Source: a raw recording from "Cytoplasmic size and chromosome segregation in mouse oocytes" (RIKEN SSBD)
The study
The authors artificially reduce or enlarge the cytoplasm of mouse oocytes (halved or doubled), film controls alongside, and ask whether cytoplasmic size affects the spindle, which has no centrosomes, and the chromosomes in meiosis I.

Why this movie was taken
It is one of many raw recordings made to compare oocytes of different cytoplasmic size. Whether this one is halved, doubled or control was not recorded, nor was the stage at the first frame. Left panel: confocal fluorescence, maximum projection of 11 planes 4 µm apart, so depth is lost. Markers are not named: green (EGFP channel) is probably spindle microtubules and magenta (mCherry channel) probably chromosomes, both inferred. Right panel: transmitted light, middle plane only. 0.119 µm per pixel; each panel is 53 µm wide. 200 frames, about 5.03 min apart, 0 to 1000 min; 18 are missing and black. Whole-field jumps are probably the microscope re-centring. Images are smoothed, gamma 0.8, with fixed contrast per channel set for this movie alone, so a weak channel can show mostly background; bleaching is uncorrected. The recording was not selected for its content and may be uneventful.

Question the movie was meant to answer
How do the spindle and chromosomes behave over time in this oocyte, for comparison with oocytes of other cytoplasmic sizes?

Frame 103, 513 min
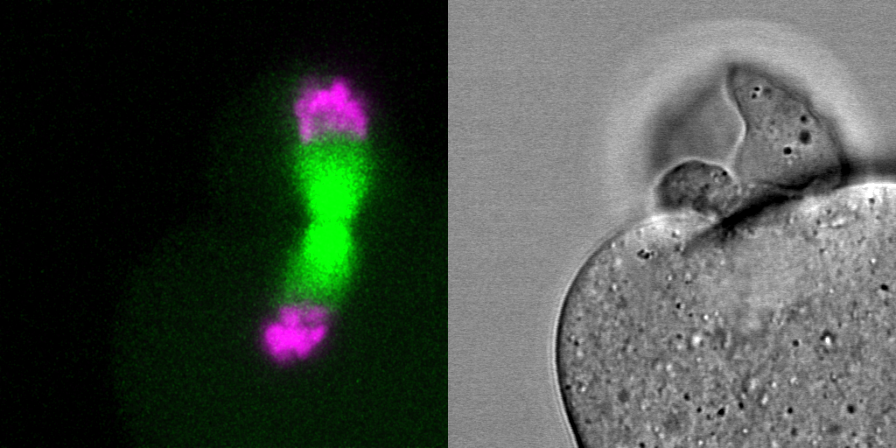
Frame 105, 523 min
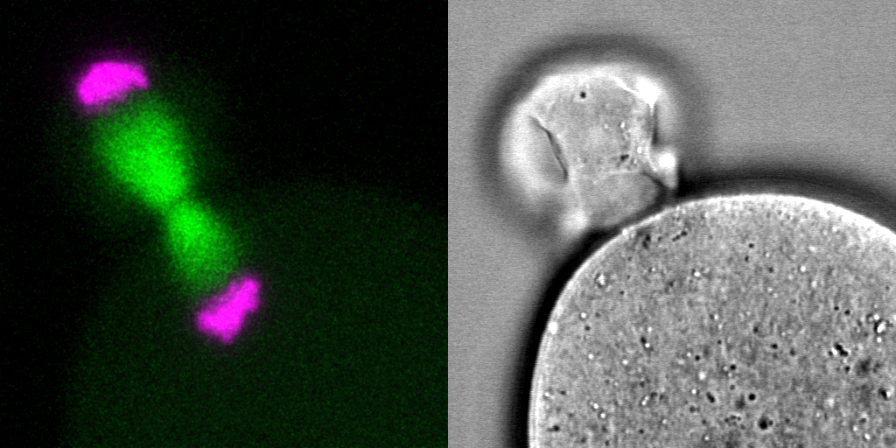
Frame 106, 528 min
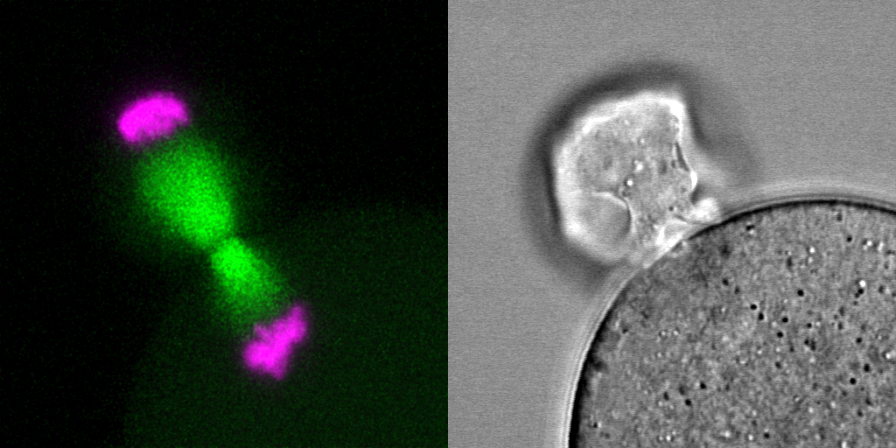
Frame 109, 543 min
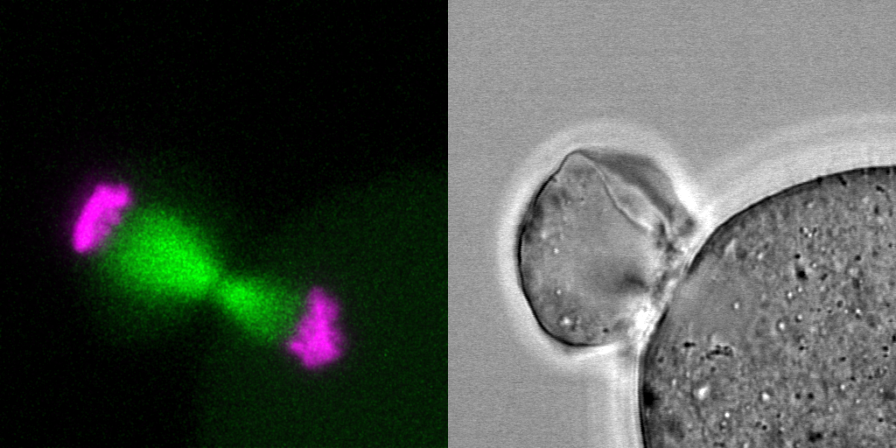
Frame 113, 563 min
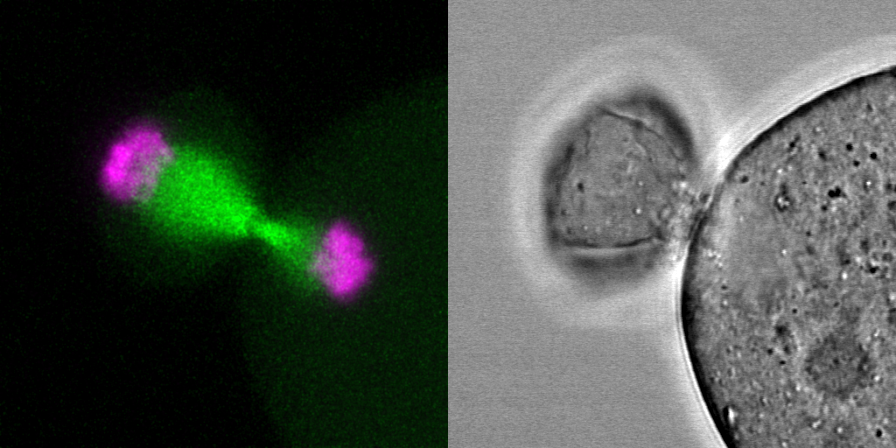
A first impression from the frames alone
Anaphase I starts with the spindle lying along the cortex; one set then swings out through the furrow. Seen: at 482 min the spindle lies under a smooth cortex with its axis roughly along it. By 497 min the sets are about 10 µm apart, by 503 min they are about 22 µm apart and the spindle is bent, and by 513 min it spans the neck. Established: most mouse oocytes in other work enter anaphase with the spindle roughly perpendicular to the cortex (PMC6168559). Inference: in a cell about 60 µm wide, little migration may be needed. Elongation against a nearby curved cortex could buckle the spindle and turn it, so that elongation itself would do the orienting.

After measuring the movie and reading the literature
Egg spindle starts sideways, then turns outward
In this small mouse egg cell the spindle lay flat along the cell surface when the chromosomes began to separate, then turned within about 20 minutes to push one set into the polar body, a route already described in mouse oocytes; what turns it was not tested.

To make a small polar body, a mouse oocyte usually brings its spindle to the surface end-on. In this oocyte it did not. Of three dividing oocytes examined, two (this one and L33) began anaphase I with the projected spindle axis nearly along the cortex; the third, L13, was oblique and tilted in depth. A fourth never divided.

Here the metaphase spindle drifted from about 20 to 11 µm from the cortex before anaphase, so some migration did occur. At frames 95-100 its axis was within 8 degrees of the local tangent. Relative to the cell centre it then turned from 80-84 degrees off radial at 498 min to 9 degrees at about 518 min. The intermediate angle at frame 103 is 16 or 31 degrees depending on the fit. Camera re-centring cannot produce this, since the angle is measured against the cell. Projection could in principle hide a tilt, but near-maximal projected length and sharp chromosomes in the middle plane make a steep one unlikely; only the z-stacks can settle it. Five-minute sampling and a black frame 98 limit the timing.

The cause is untested, because neither actin nor inhibitors are available. The evidence is mixed. At onset the spindle bows slightly outward, by 0.5-1.0 µm, as the first reader's confinement idea would predict; at frame 101 the bend is undetermined; at frames 102-103 it is about 2 µm inward. L13 reaches 4.7 µm inward, L33 shows no inward bend at early anaphase. An inward bend would fit a furrow pressing on the midzone, but a direct test found no dent there: the projected edge bulges 6-9 µm outward at frames 101-103, although a projection can hide a groove. A bulge is present by frame 101, so the outer set moves within a protrusion rather than through a closed furrow. Elongation may contribute; as the sole driver it is neither shown nor excluded.

The behaviour is in print. PMC6168559, the nearest paper opened, describes cortical non-perpendicular spindles in untreated meiosis I oocytes that recover asymmetry by migration and protrusion (13 oocytes), and cites an earlier claim of a 90-degree turn. Furrow-driven rotation is established for meiosis II (PMC8448345, PMC3179692). The source paper could not be opened and its abstract does not mention spindle angle.

All four cells have similar fitted radii of 27-32 µm, so no link to cytoplasmic size can be claimed. What remains is a clear example of a known route, and a question for the z-stacks: does the angle at anaphase onset differ between halved, control and doubled oocytes?

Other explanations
1. Elongation buckles the spindle against the curved cortex and turns it (first reader). For: at f100 the spindle bows outward by 0.5-1.0 µm, as a rod following the wall would, and separation doubles (9 to 22 µm) just before the swing. L13 f100 (-0.7 to -1.7) and L33 f88-89 (mostly slightly negative) agree. Against: by f102-103 the bend is inward, and in L13 it reaches 4.7 µm inward at a separation of only 18 µm; the cortex is already bulging, not confining, at f101. However, buckling has no fixed direction once the wall yields, so shape alone does not exclude it. Sole cause about 0.15; contributor open.
2. Near-side furrow pushes the midzone in. See best explanation; about 0.3. A projection of 11 planes can hide a groove, so its absence is weak evidence.
3. Projection artefact, spindle already steep in depth. Against for the main cell: near-maximal length, middle-plane focus. About 0.1. For L13 depth tilt is evident before anaphase, so its 24-35 deg is not a 3D angle.
4. Rotation of the whole cell or re-centring. It turns the image, but the angle to the cell centre falls from 80-84 to 9 deg by f104. About 0.03.

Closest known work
Nearest: PMC6168559 (opened). Same: untreated mouse meiosis I, cortical spindles non-perpendicular at anaphase onset; when one pole anchors to the cortex, furrowing is delayed and migration with protrusion gives an asymmetric division (n=13, Fig. 8f). It also cites Elbaz 2010 (not opened) for a parallel metaphase I spindle turning 90 deg after anaphase. Differs: not size-manipulated; non-perpendicular there means more than 10 deg; no bend reported in the passages read. Left as new: only the bend sequence in two cells, and a possible link to small cells that is untested.
PMC8448345 (opened): meiosis II rotation by furrow ingression plus cortical attraction.
PMC3179692 (passages): unilateral midzone furrow and cap protrusion rotate the meiosis II spindle.
PMC3690527 (passages): two protrusions in meiosis II; first polar body can form without functional Cdc42.
PMC7341875 (passages): analysed only spindles in the horizontal plane that kept the same orientation.

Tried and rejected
My first bend measure took its sign from which side held more cytoplasm; the sign failed at f103 (-2.2), and was replaced by the cell-centre sign at three thresholds. My first draft used the bend to argue against buckling while passing over the outward bow at f100; that is corrected. Free-radius circle fits gave 16 deg at f103, the locked fit 31. K-means separation is meaningless before anaphase. Chromosome spread served only to locate anaphase. Identity of the expelled set from f100 to f101 is not claimed. Edge offset over the midzone is unreliable from f104 on, when the ray runs into the polar body.

